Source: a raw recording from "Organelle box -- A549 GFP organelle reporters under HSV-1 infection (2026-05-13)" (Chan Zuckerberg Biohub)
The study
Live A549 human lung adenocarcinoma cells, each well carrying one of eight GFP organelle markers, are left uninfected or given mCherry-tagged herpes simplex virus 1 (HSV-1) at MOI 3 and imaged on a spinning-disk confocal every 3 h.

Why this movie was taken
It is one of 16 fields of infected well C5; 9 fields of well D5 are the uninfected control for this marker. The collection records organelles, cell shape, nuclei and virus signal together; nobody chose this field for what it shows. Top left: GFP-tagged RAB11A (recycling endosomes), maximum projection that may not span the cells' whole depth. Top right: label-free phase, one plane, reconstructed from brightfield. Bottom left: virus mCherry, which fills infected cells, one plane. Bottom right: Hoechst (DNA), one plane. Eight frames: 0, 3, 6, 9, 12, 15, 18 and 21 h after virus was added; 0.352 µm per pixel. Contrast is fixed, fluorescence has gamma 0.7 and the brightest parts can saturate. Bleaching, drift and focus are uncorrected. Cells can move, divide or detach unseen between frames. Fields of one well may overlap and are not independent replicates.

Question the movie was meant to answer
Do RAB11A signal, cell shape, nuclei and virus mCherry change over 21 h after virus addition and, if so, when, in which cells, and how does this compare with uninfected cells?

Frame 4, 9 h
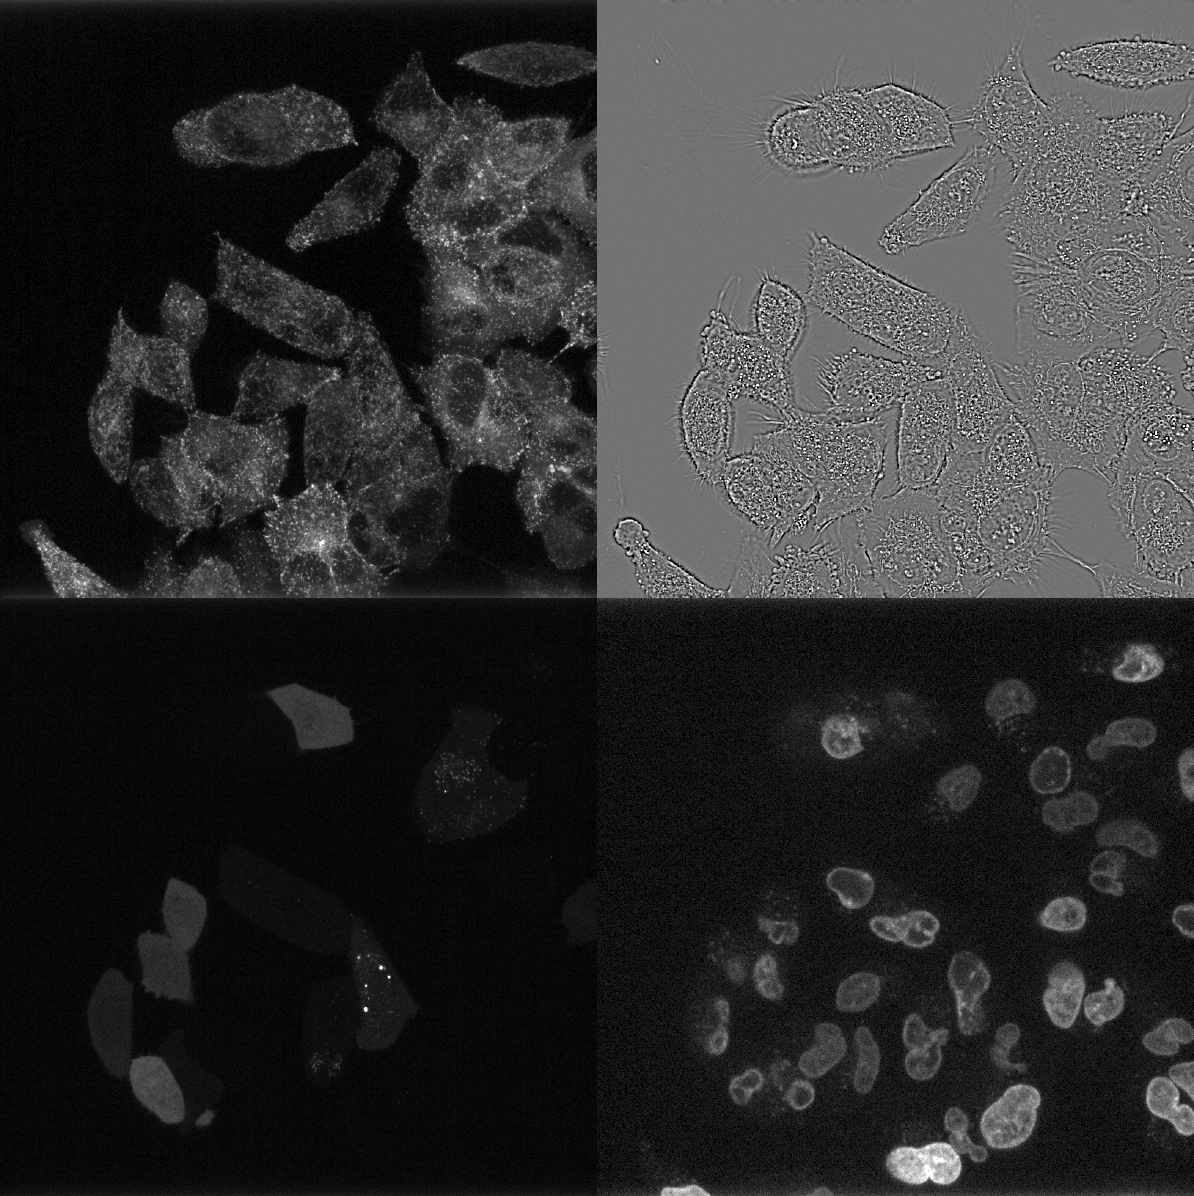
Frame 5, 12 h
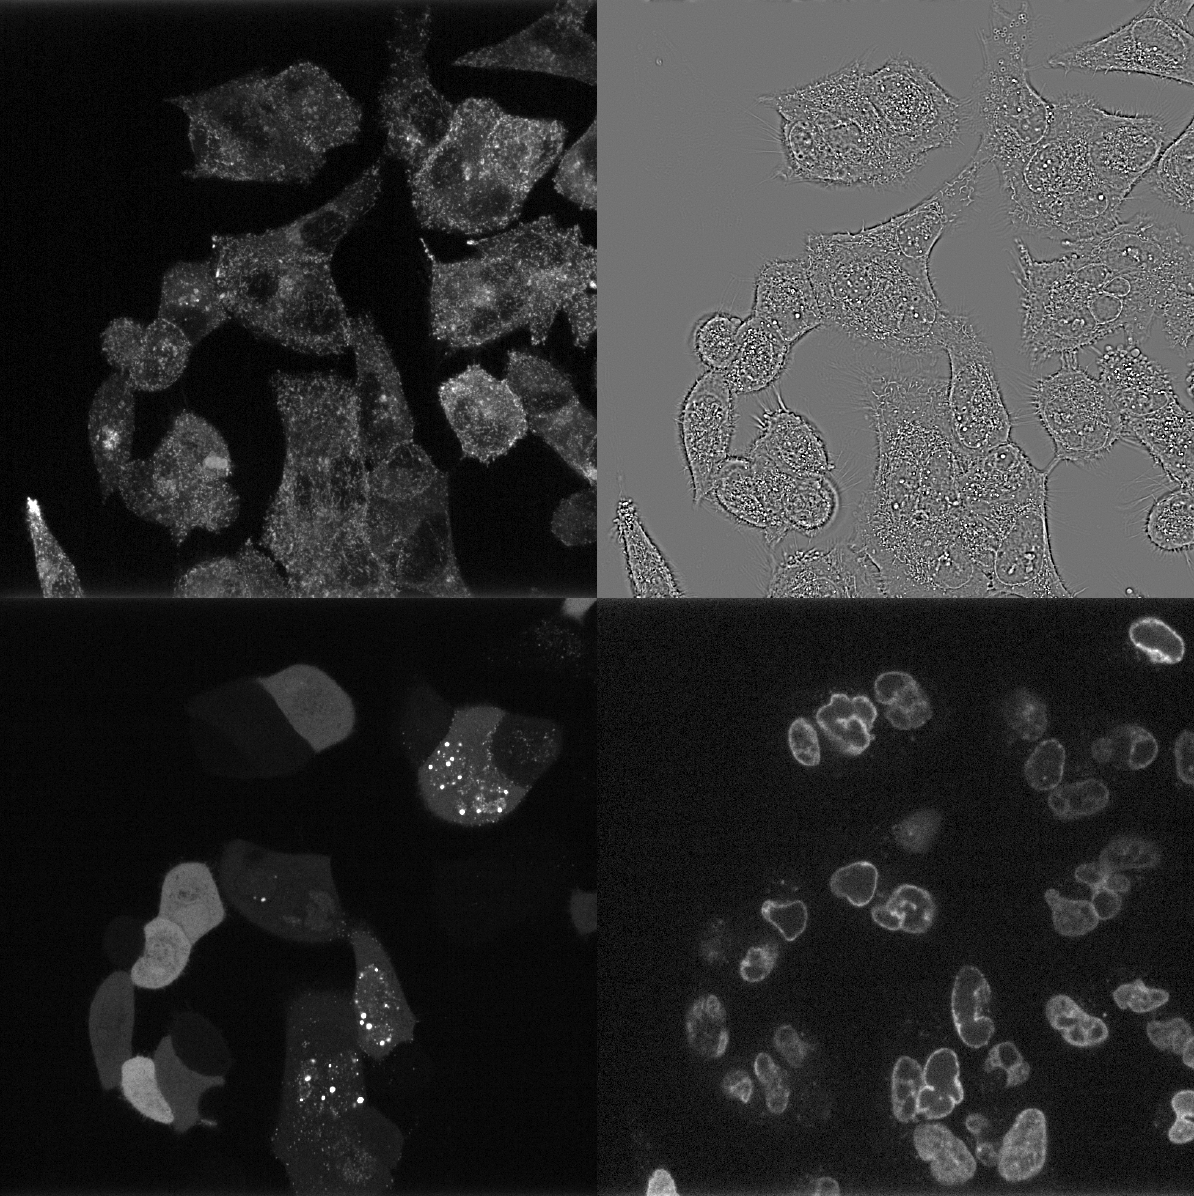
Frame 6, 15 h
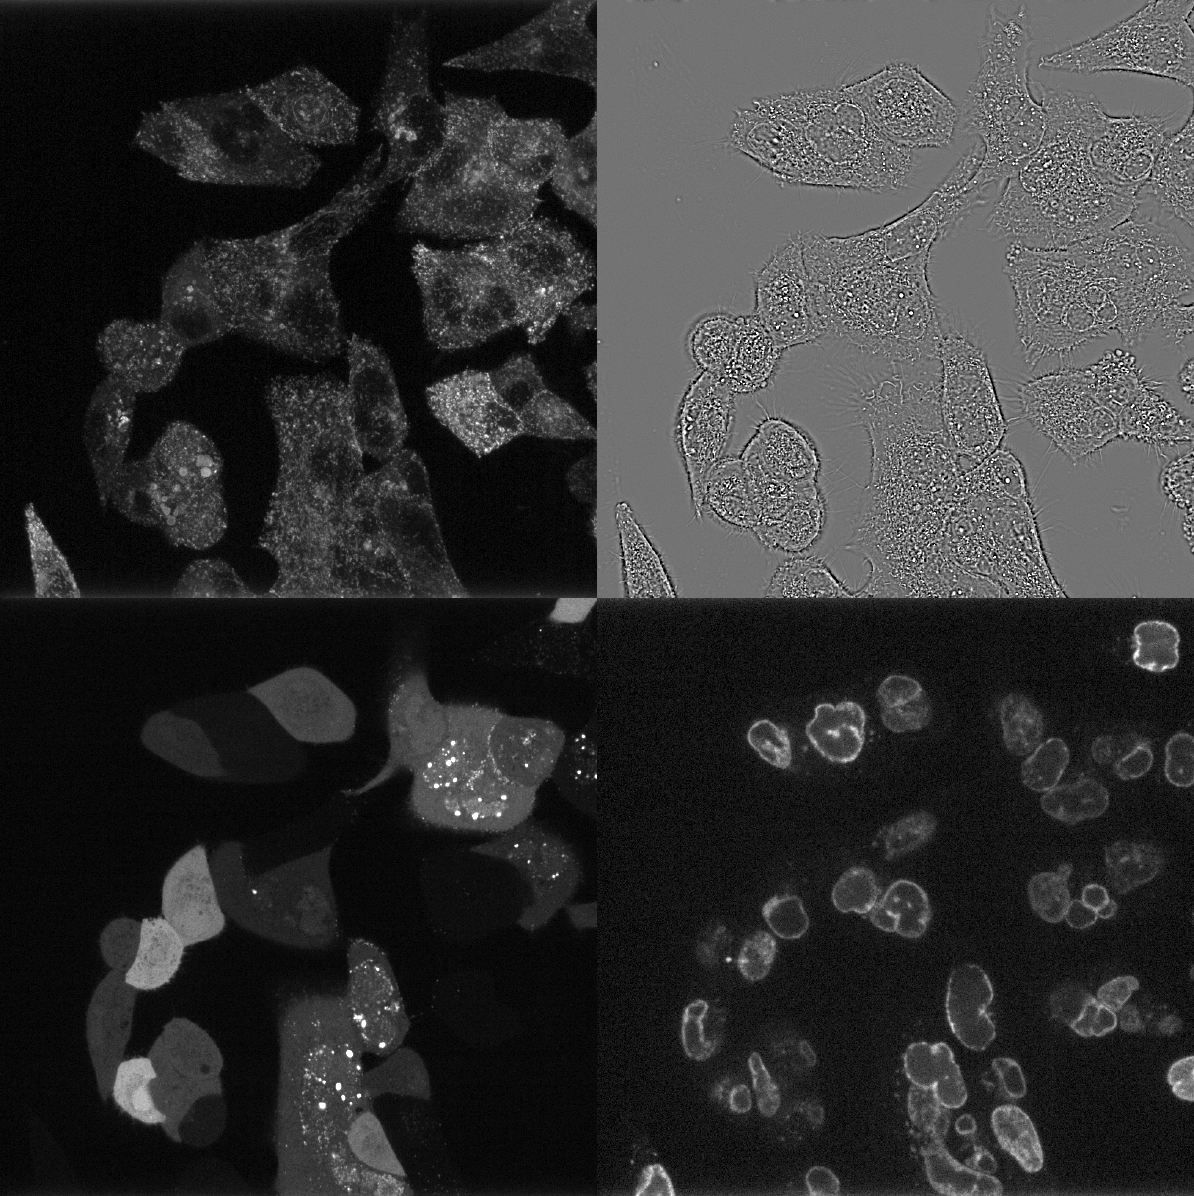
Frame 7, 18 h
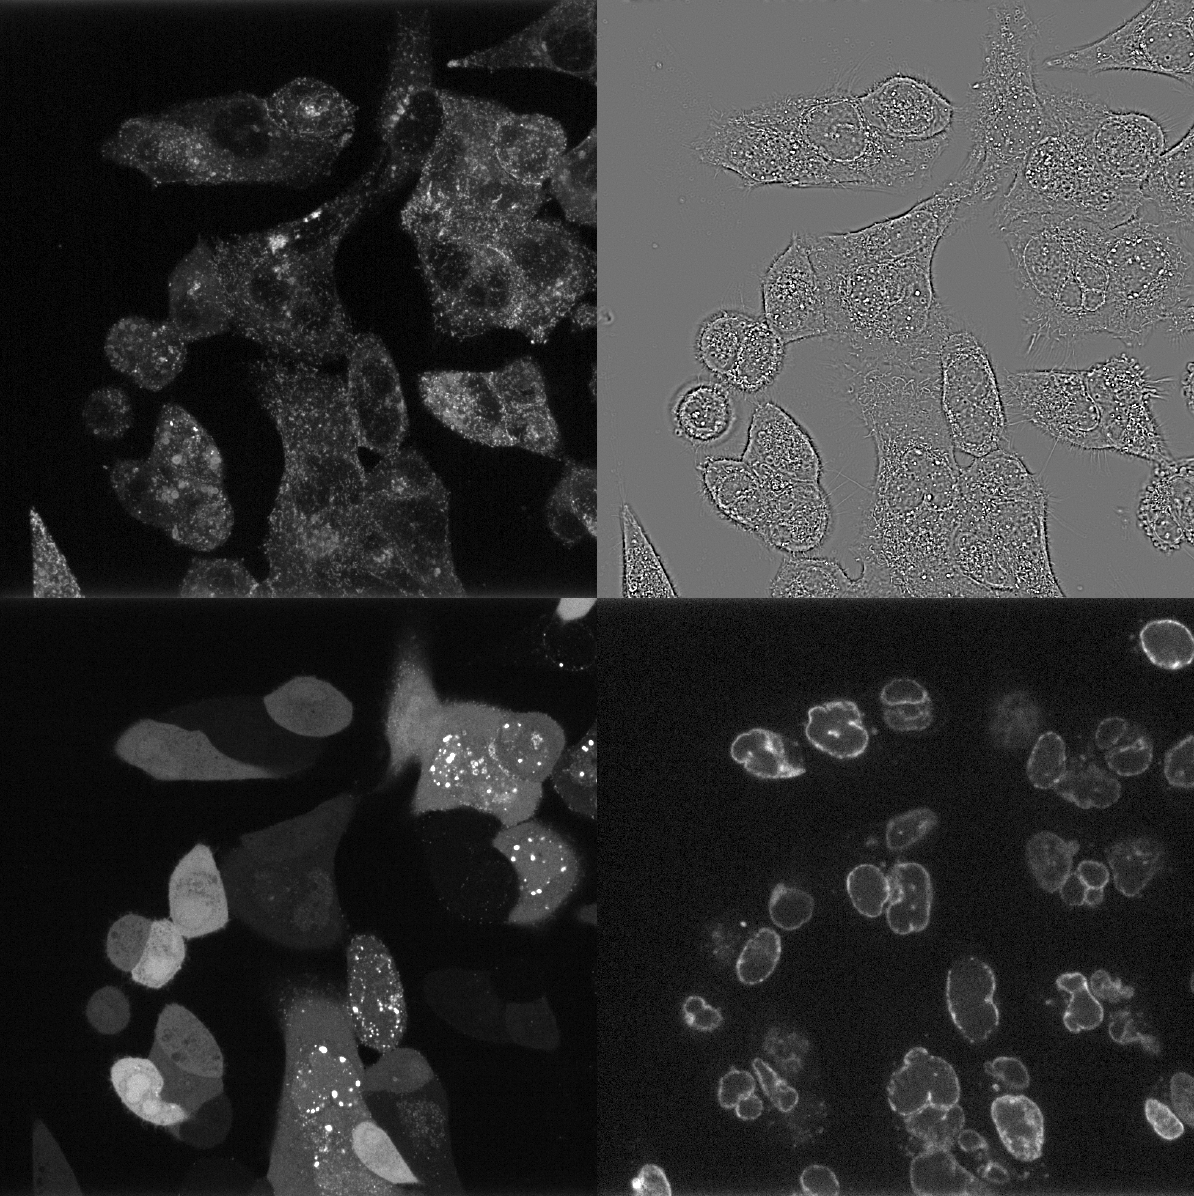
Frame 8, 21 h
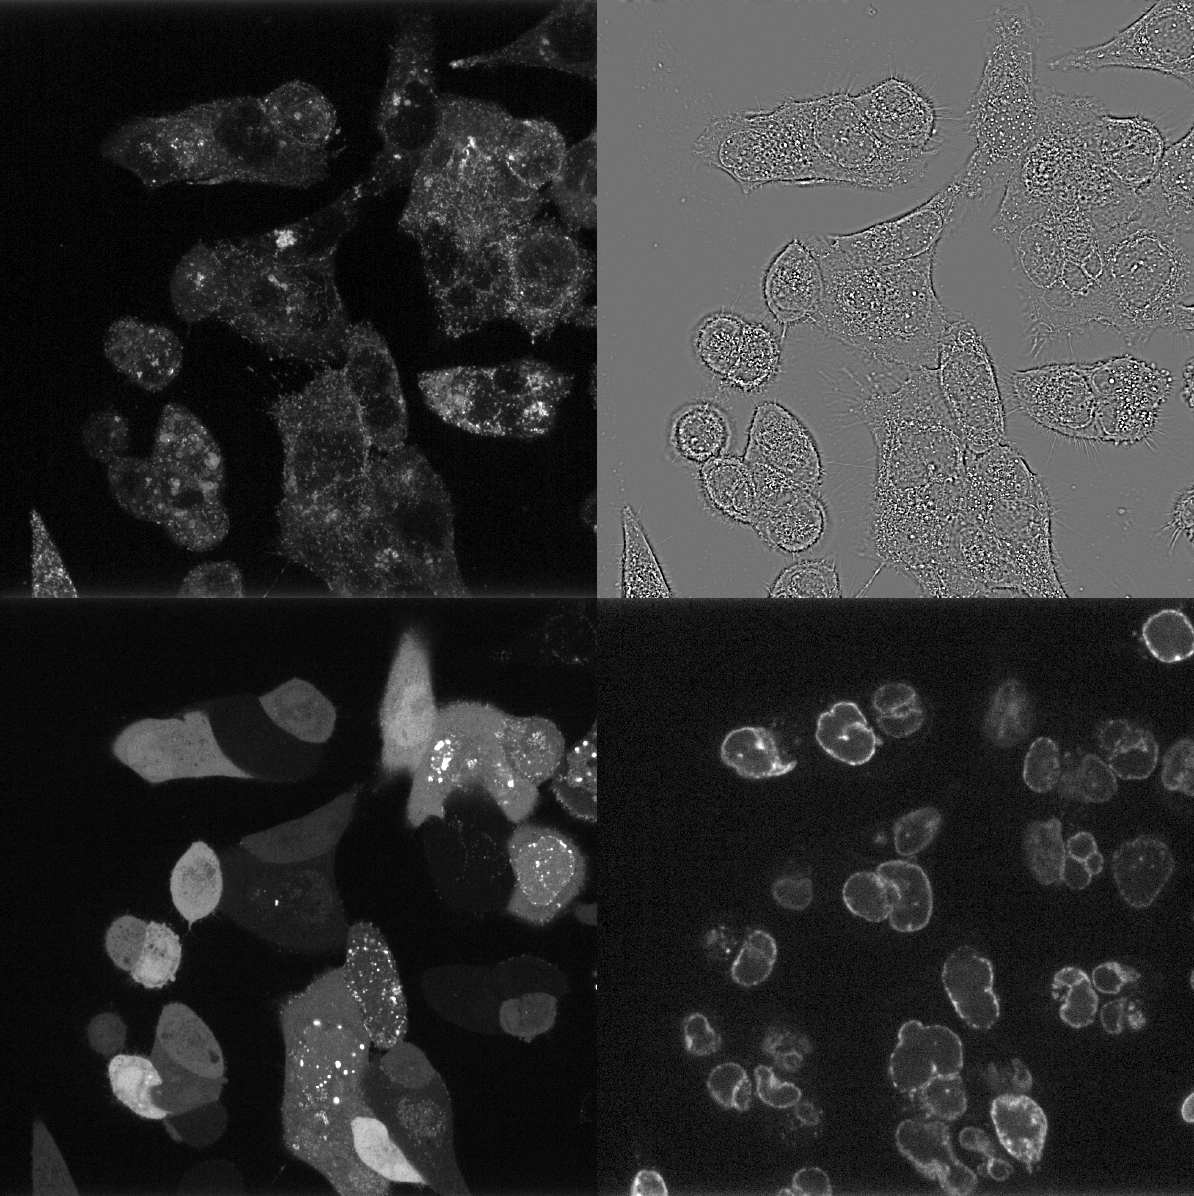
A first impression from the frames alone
MCherry inclusions form in dim cells, while the brightest cells stay smooth. Seen: at 9 h inclusions are already present in cells whose diffuse mCherry is very weak. The brighter left-edge cells and the upper group's first responder have none then and still look smooth at 21 h. The narrow central-island cell stays dim but full of puncta for 12 h. Inference: this order argues against simple concentration-driven aggregation of the reporter. Acid-stable mCherry could instead build up in endolysosomes by autophagy or by uptake of material from neighbours, or these cells may be in a different infection state that degrades or sequesters the product. This goes beyond the earlier note that two distributions exist, because timing and brightness run opposite to the aggregation explanation.

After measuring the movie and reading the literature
Bright viral dots are nuclear, not in lysosomes
In herpes-infected lung cells the large bright dots of the red viral label lie mostly inside the nucleus, in cells whose DNA is already pushed to the nuclear edge, and they can start in faintly red cells while some strongly red cells have none; this resembles known nuclear clumps of tagged viral capsid protein more than material trapped in lysosomes.

What cannot be tested comes first. The record does not name the viral protein carrying mCherry, and no lysosome marker, capsid stain or drug is present, so the cause of the dots is inferred.

The first reader saw dots at 9 h in faintly red cells while bright cells were smooth, and suggested lysosomal build-up. At 9 h this is seen: 3 of 3 named dotted cells have diffuse levels of 4-9, and 0 of 5 named smooth cells, at 11-38, have spots. Planted large spots were recovered at 0.97 in the bright cells; small ones would often be missed, and later only the largest are reliably found. So the claim is narrowed to large foci at 9 h.

The inverse pattern is local. Large foci correlate with brightness at -0.44 in the main movie at 9 h, about zero by 12 h, and positively in 8 of 9 field/times from three other fields of the same well. That partly restores a role for concentration. What repeats is coexistence: 11 of 20 brightest-quartile nuclei at 9 h have no spot, while dim cells can have many.

The lysosomal reading fails for the large foci. They are nuclear in 8 of 8 field/times (0.69-0.89 against 0.43-0.52 with shifted nuclei), significantly in 6 of 8; the other two have 5-6 spots. Small dots are not reliably nuclear: no excess in 4 of 8. These may be exported particles or vesicles; they lie on slightly raised RAB11A signal, which a projection cannot settle.

Dotted nuclei have DNA pushed further to the rim than spot-free infected nuclei in 8 of 8 field/times at 9-12 h, but in only 2 of 4 at 21 h. This favours infection stage as the main difference early on. Against simple staging, only 2 of 12 trackable smooth nuclei gained spots by 12 h, so a mixed stock or free reporter in smooth cells stays possible.

The mCherry image is one plane, so projection did not create the dots, but that plane can hide dots elsewhere and favour in-focus nuclei. Gamma was undone; large foci saturate, so their sizes are lower bounds. No averaging or frame skipping was applied by the decoder; cells were nonetheless sampled only every 3 h.

The nearest opened paper, PMC3432071, describes single, grainy and aggregated nuclear VP26 over 4-12 h with cytoplasmic dots. Capsid-type fusion foci are my best reading, about 65%. The remaining novelty is small: an association with nuclear state in one well.

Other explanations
1. Endolysosome/autophagy/uptake (first reader): about 5% for large foci, because they are intranuclear. Open for small cytoplasmic dots, perhaps 25%: these are on slightly higher RAB11A-GFP than nearby cytoplasm (9.9 against 4.0, n=415, 60% of spots above their local null). Nuclear dots do not (-2.6 against -2.5), which argues against bleed-through; GFP is a projection, so shared position is not shown in depth. LAMP1 was not tested.
2. Concentration-driven aggregation: about 20% as a contributor. For: large foci correlate positively with diffuse level in 8 of 9 other field/times. Against as a fixed whole-cell threshold: 3 of 3 main cells have spots at 4-9 while 0 of 4 at 20-38 do. Local nuclear concentration untested.
3. Mixed stock or free/cleaved mCherry in smooth cells: about 25%, compatible with the best reading. For: only 2 of 12 tracked smooth nuclei converted by 12 h; bright smooth cells exist in all four fields. Against: those 2 conversions, though superinfection could give them. Genotype untested.
4. Another nuclear viral protein or nuclear body rather than capsid: about 15%.
5. Focus or detection artefact: about 10% for large foci in bright cells at 9 h; much more likely for small dots, which would be missed. Spot-free nuclei may also be more out of plane, which would lower both spot counts and rim/centre.

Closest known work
Nearest: PMC3432071 (opened), tagged HSV-1 VP26: nuclei classed none/single/grainy/aggregate over 4-12 h, with cytoplasmic capsid dots; aggregates depend on tag, cell type and time. Same: nuclear grains and large foci in the same time window, cytoplasmic dots. Differs: known construct, fixed Vero and other cells. Left as new: only that, in live A549 cells of one well, foci go with DNA margination better than with diffuse reporter level; not seen in the passages read.
PMC5977239 (opened in part): VP26-mNeonGreen HSV-2, nuclear, cytoplasmic and membrane signal, occasional wholly fluorescent rounded cells; reviews aggregates of earlier fusions.
PMC7948757 (opened in part): single-cell staging with ICP0/gC reporters and eYFP-VP26/gM-mCherry; describes chromatin displaced to the nuclear edge.
PMC6570482 (opened in part): cell-to-cell variability in timing and level of HSV-1 expression; no puncta.
PMC12716837, PMC2913958: abstracts only.

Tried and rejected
Hessian detector with a brightness-proportional threshold: spike-in recall 0.00-0.11 for typical spots in bright cells at 9 h, so its zeros were discarded; redone noise-scaled. Counts in a check use that cruder detector and are superseded by a check. Nuclear/perinuclear ratio: circular, failed when corrected (4 of 12), dropped. Earlier statement that smooth nuclei often have marginated DNA: visible in some left-edge cells, but only 4/23, 7/38 and 11/44 spot-free nuclei exceed a rim/centre ratio of 1.15 at 9, 12 and 21 h, so it was narrowed. Earlier area-share comparison replaced by a shifted-mask null. A script with no output was rerun. A check's 9 h value for the narrow cell is off-centre; 9.0 from a check is used. Automatic tracking is conservative and missed a C5_8 cell that looks converted by eye. Nuclei, not cells, are the units, and multinucleate cells are counted more than once; p values are descriptive.

